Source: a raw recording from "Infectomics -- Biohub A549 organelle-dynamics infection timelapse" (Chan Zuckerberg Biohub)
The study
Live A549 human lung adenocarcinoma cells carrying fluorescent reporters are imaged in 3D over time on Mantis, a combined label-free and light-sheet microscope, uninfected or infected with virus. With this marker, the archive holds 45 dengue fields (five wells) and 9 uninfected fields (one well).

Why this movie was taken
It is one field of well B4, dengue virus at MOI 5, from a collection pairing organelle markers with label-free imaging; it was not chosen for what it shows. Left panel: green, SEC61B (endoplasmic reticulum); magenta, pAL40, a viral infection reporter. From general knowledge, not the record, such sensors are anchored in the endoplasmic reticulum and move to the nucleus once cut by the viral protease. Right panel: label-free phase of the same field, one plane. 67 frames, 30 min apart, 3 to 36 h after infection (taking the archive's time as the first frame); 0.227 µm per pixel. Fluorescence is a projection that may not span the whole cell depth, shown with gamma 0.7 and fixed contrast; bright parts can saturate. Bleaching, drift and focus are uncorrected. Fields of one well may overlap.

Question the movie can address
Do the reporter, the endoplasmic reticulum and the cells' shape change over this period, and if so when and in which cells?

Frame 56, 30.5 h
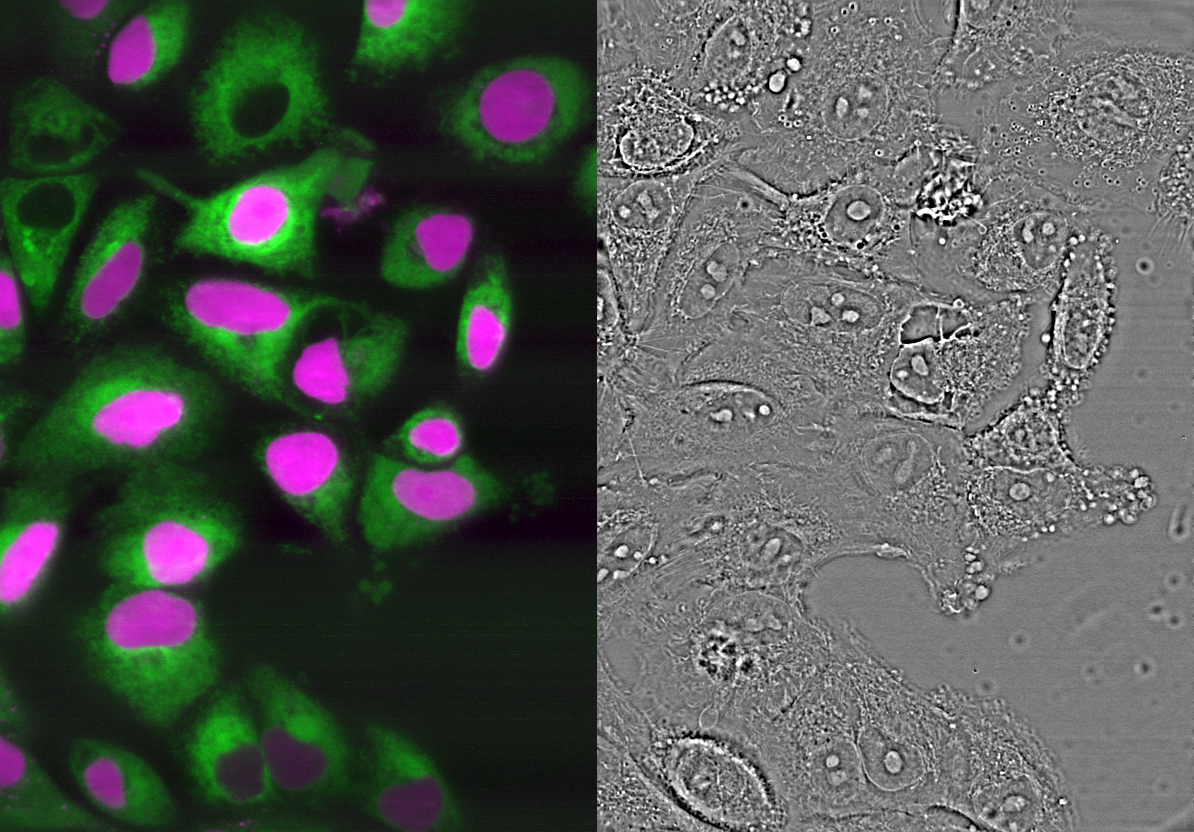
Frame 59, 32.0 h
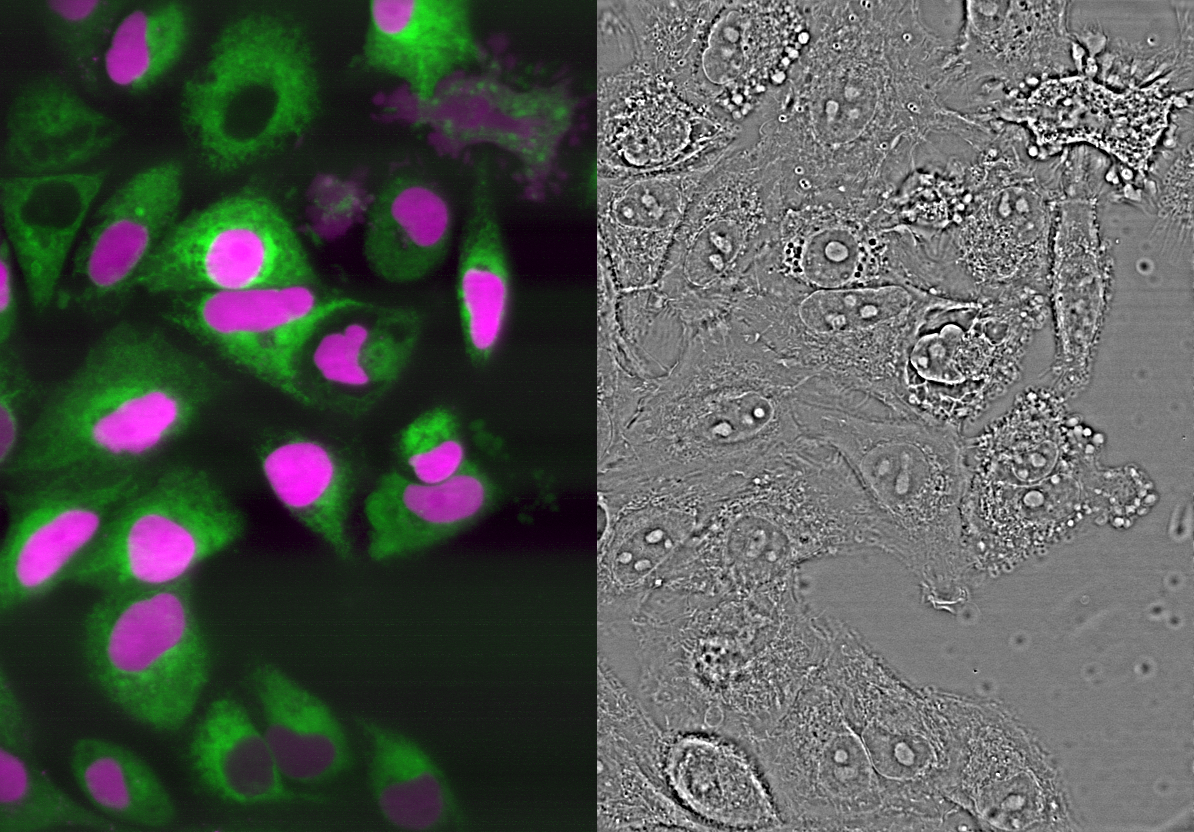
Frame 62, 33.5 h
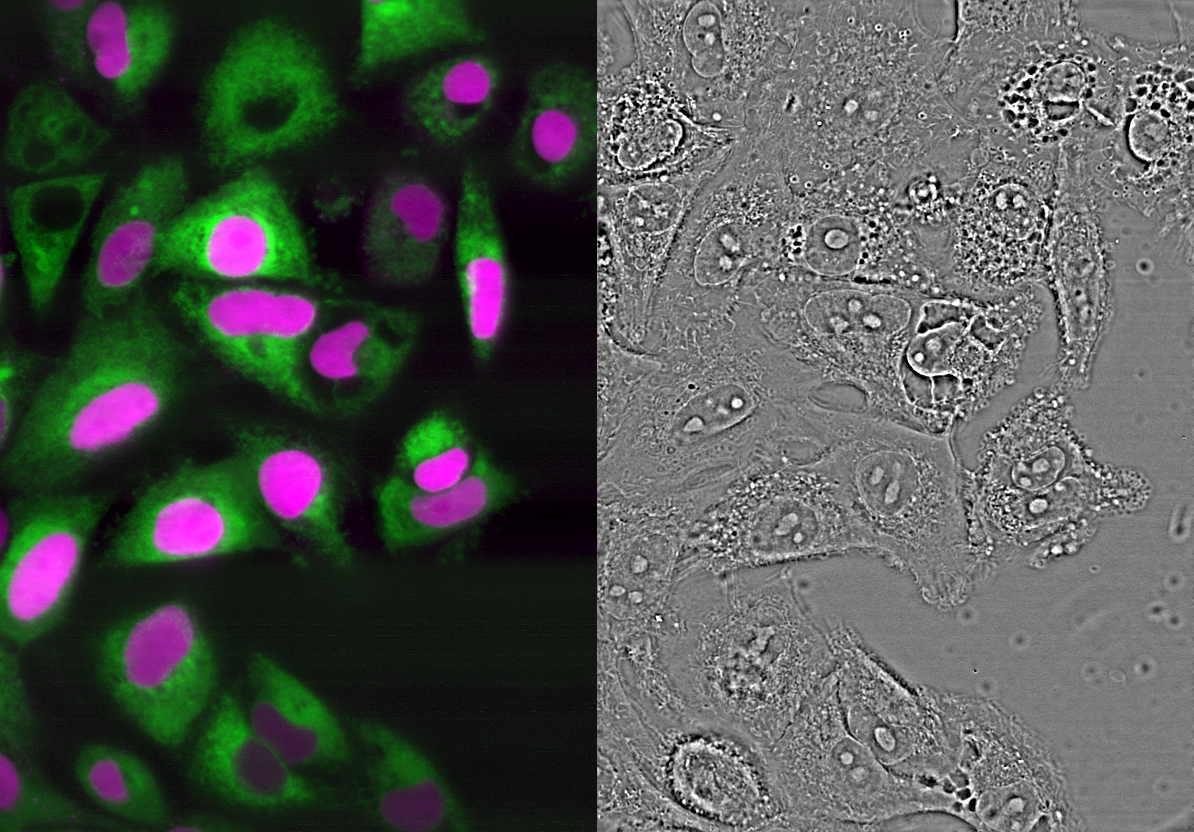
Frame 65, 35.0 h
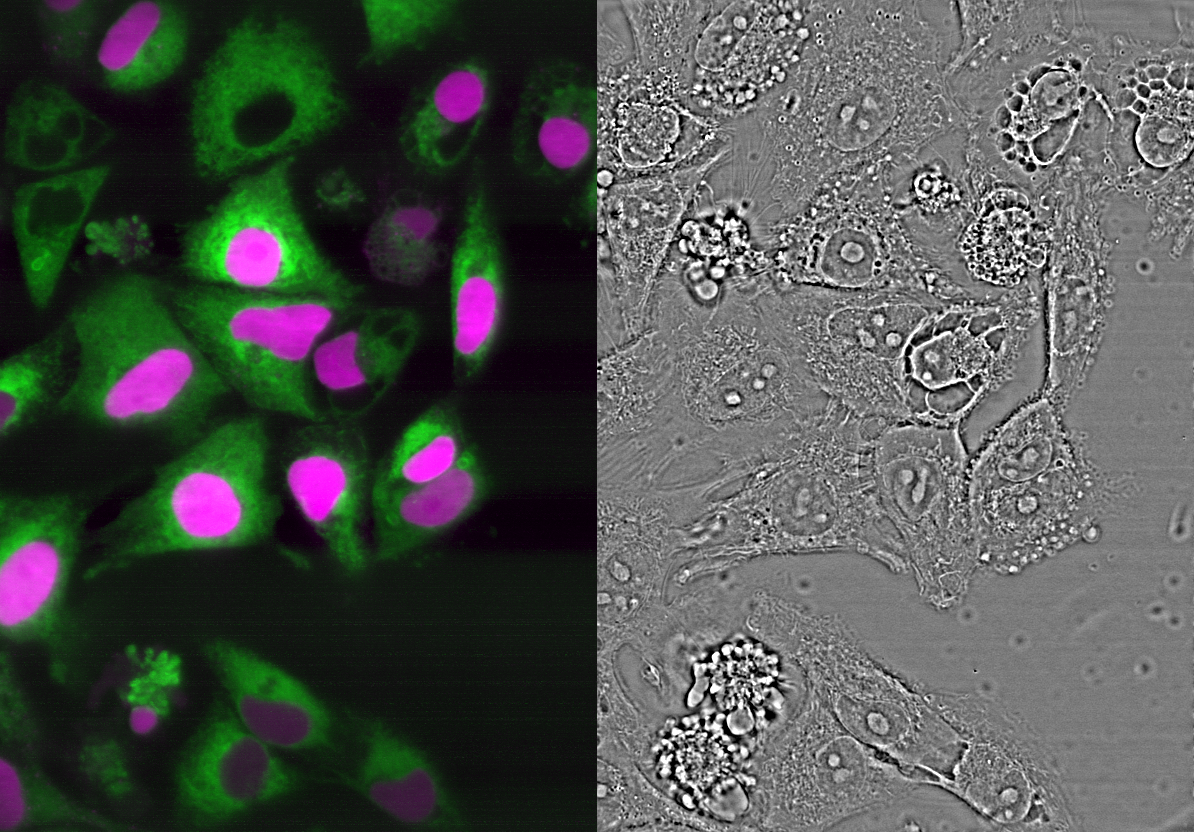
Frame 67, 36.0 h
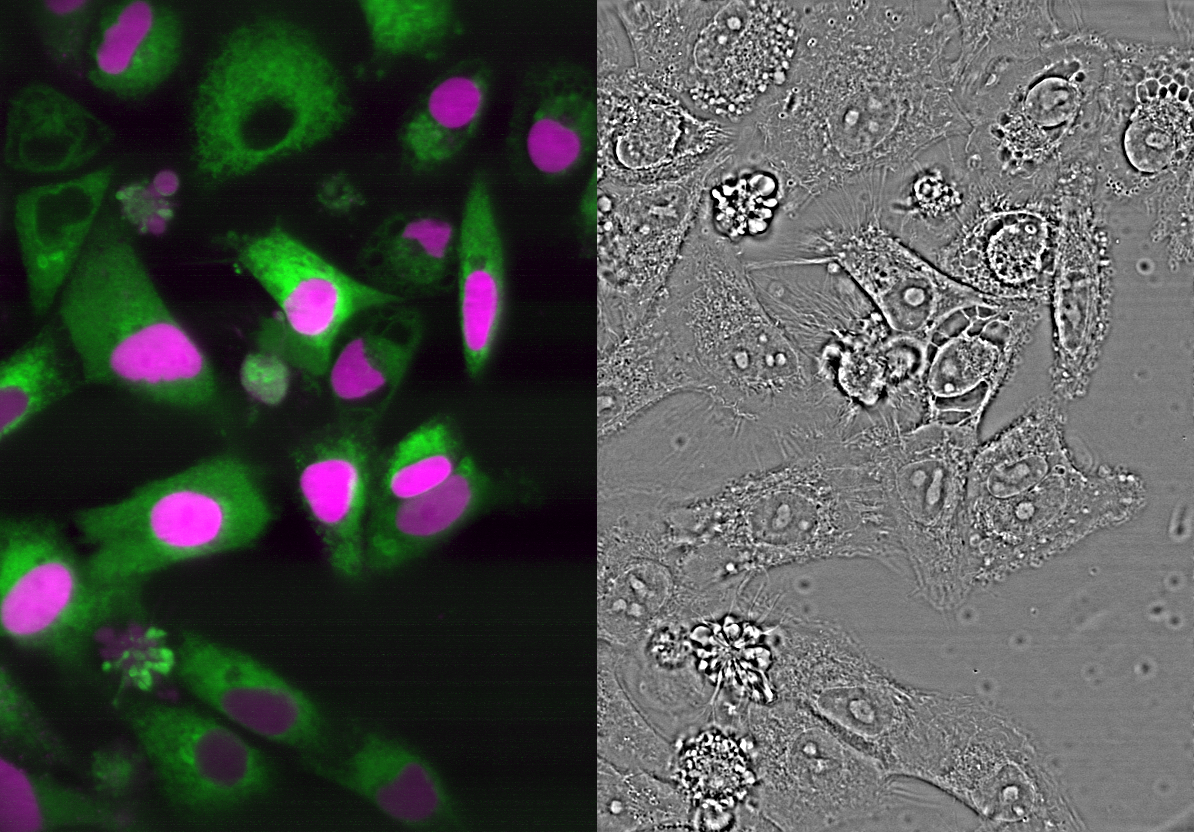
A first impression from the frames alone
A dying-looking cell spills pAL40 into its cytoplasm and then regains a sharp, smaller pAL40-filled nucleus. Seen: from 33.5 to 35.0 h this cell condenses and vacuolates, and pAL40 appears across its cytoplasm with a blurred nucleus; by 36.0 h a clear notched nucleus and lacy SEC61B return, without division. Established: nuclear envelopes can rupture and be resealed in interphase, after which importable proteins return. Inference: a rupture-and-repair episode under vacuole pressure, in a cell that would have been scored as dead from one frame. Rounding and refocusing could mimic part of it.

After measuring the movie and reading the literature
Failing infected cell loses, then regains, nuclear reporter
In one dengue-infected cell that looked close to death, a nuclear reporter spread through the cytoplasm for about two hours and then, without division, what was left of it was gathered back into a smaller, dented nucleus.

This is one cell, and neither the mechanism nor the role of dengue could be tested: there are no optical sections, rupture marker, DNA channel or uninfected cell with nuclear reporter.

What is seen. A daughter of a division at 23.5 h carries pAL40 almost wholly in its nucleus until 33.0 h. Its sister died around 28.5 h. At 33.0 h its cytoplasm turns granular in phase. At 33.5 h reporter appears through the cytoplasm while the nucleus is still round with visible nucleoli. By 34.0-35.0 h the cell has contracted and vacuolated, and the nuclear-to-cytoplasmic ratio has fallen from about 40 to 3.0-3.7. At 35.5 h the cytoplasm is dark again (ratio 57) and the nucleus is a sharp crescent of under half its former area.

Between 35.0 and 35.5 h whole-cell reporter is flat (458 to 435) while the nuclear part rises from 193 to 328. Cytoplasmic SEC61B rises as reporter there falls. Refocusing alone would not do both.

What speaks against or weakens it. SEC61B in the mask also falls and recovers, so shape and depth contribute. Field background drops at 33.5 h. The cell was already dimming, and a neighbour's nucleus dims 22% over the same frames, without a rebound, so the missing half of the reporter is not all leakage. Masks touch neighbours at the end.

A completed mitosis is excluded by the single returning nucleus; an abortive one is unlikely, 10 h after the last division, but not excluded. This cell's birth shows that refill within one or two frames is ordinary.

The reader's mechanism is only partly supported. Rupture with repair fits, and temporary failure of pores or import drive fits as well. Vacuole pressure is poorly supported: the leak precedes the large vacuoles, and the one measured vacuolated neighbour does not leak. 'Survivor' is too strong, with two recovered frames before the movie ends.

Of 53 late screen hits inspected in five infected movies, only this cell spills and returns without dividing; at least two others spill and do not return. It repeats in 0 of 4 other infected movies.

The record has no paper. Nearest is PMC8657813, which times rupture repair by NLS reporter escape and return in uninfected cells; apoptotic stress can also loosen or rupture the envelope, and dengue reduces pore proteins. What remains new is a single case in a dengue-infected, vacuolating cell.

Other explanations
(1) Projection, rounding or focus, about 8-10% as the whole cause. For: SEC61B falls and recovers, phase loses the nucleus in f63-65, field background changes at f62. Against: cytoplasmic reporter rises as nuclear falls; reporter outlines vacuoles; from f65 to f66 box SEC61B rises 98 to 142 while reporter falls 73 to 16, opposite in sign; total flat at refill. The projection probably affects absolute totals and the ratio's size.
(2) Abortive mitosis, about 8-10%. For: division gives the same spill and refill, and DNA is not imaged. Against: last division at f42, only 10 h before; one nucleus returns; no chromosome plate seen; N/C stays 3.0-3.7, against a related but not identical percentile ratio of 1.6-2.2 in four mitotic cells.
(3) Plasma membrane leak: may explain part of the missing half, as may degradation, bleaching or exit from the slab; does not explain refill.
(4) New cleavage of ER-anchored reporter: not needed, total flat and cytoplasm empties as nucleus fills.
(5) Terminal release: true of the 2 unrecovered cells; this cell differs within the movie but may have died afterwards.

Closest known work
Nearest: PMC8657813 (opened in passages): transient interphase nuclear envelope ruptures tracked by mCherry-NLS escape and re-accumulation, recovery timed from N/C. Same readout; differs: HT1080 cells, no virus, repair-factor markers used. What is left as new is only the setting: a vacuolating dengue-infected cell, n = 1.
PMC7184752 (opened in passages): review; apoptotic stress causes transient, repetitive Bax-dependent rupture of nuclear bubbles with release of nuclear proteins, and early leakiness with Ran/importin redistribution. Differs: no flavivirus in the passages read; no bubbles seen here.
PMC7354628 (opened in passages): DENV and ZIKV reduce nucleoporins, attributed to NS2B3. Offers a pore-barrier route; no recovery in the passages read.
PMC9640912 (opened in passages): ER-anchored dengue protease reporter in live U2OS cells; no leak and return in the passages read.
PMC6170572 (abstract only): anastasis, recovery of dying cells.
PMC11123513 (opened, no matching passages; abstract read): envelope reassembly and repair.
The last search, aimed at virus-infected cells, was refused because the limit was reached, so absence from print is weakly tested.

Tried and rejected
Vacuole pressure as cause (order wrong; the one measured vacuolated neighbour does not leak). Refocus as sole cause. Candidate repeat in B2 at (180,448), f48-52: nucleus leaves view or turns and returns, no clear cytoplasmic filling. B2 at (224,184), f47-51: a division giving two small nuclei. A4 f37 hits: many nuclei dim together at one frame step, taken as an imaging glitch from the hit list and not inspected. The looser candidate list was long and mostly 'lost' tracks, so a stricter screen replaced it. Not run: hand-drawn masks for the mass balance; a count of all vacuolated cells that do not leak; the same screen on early frames.

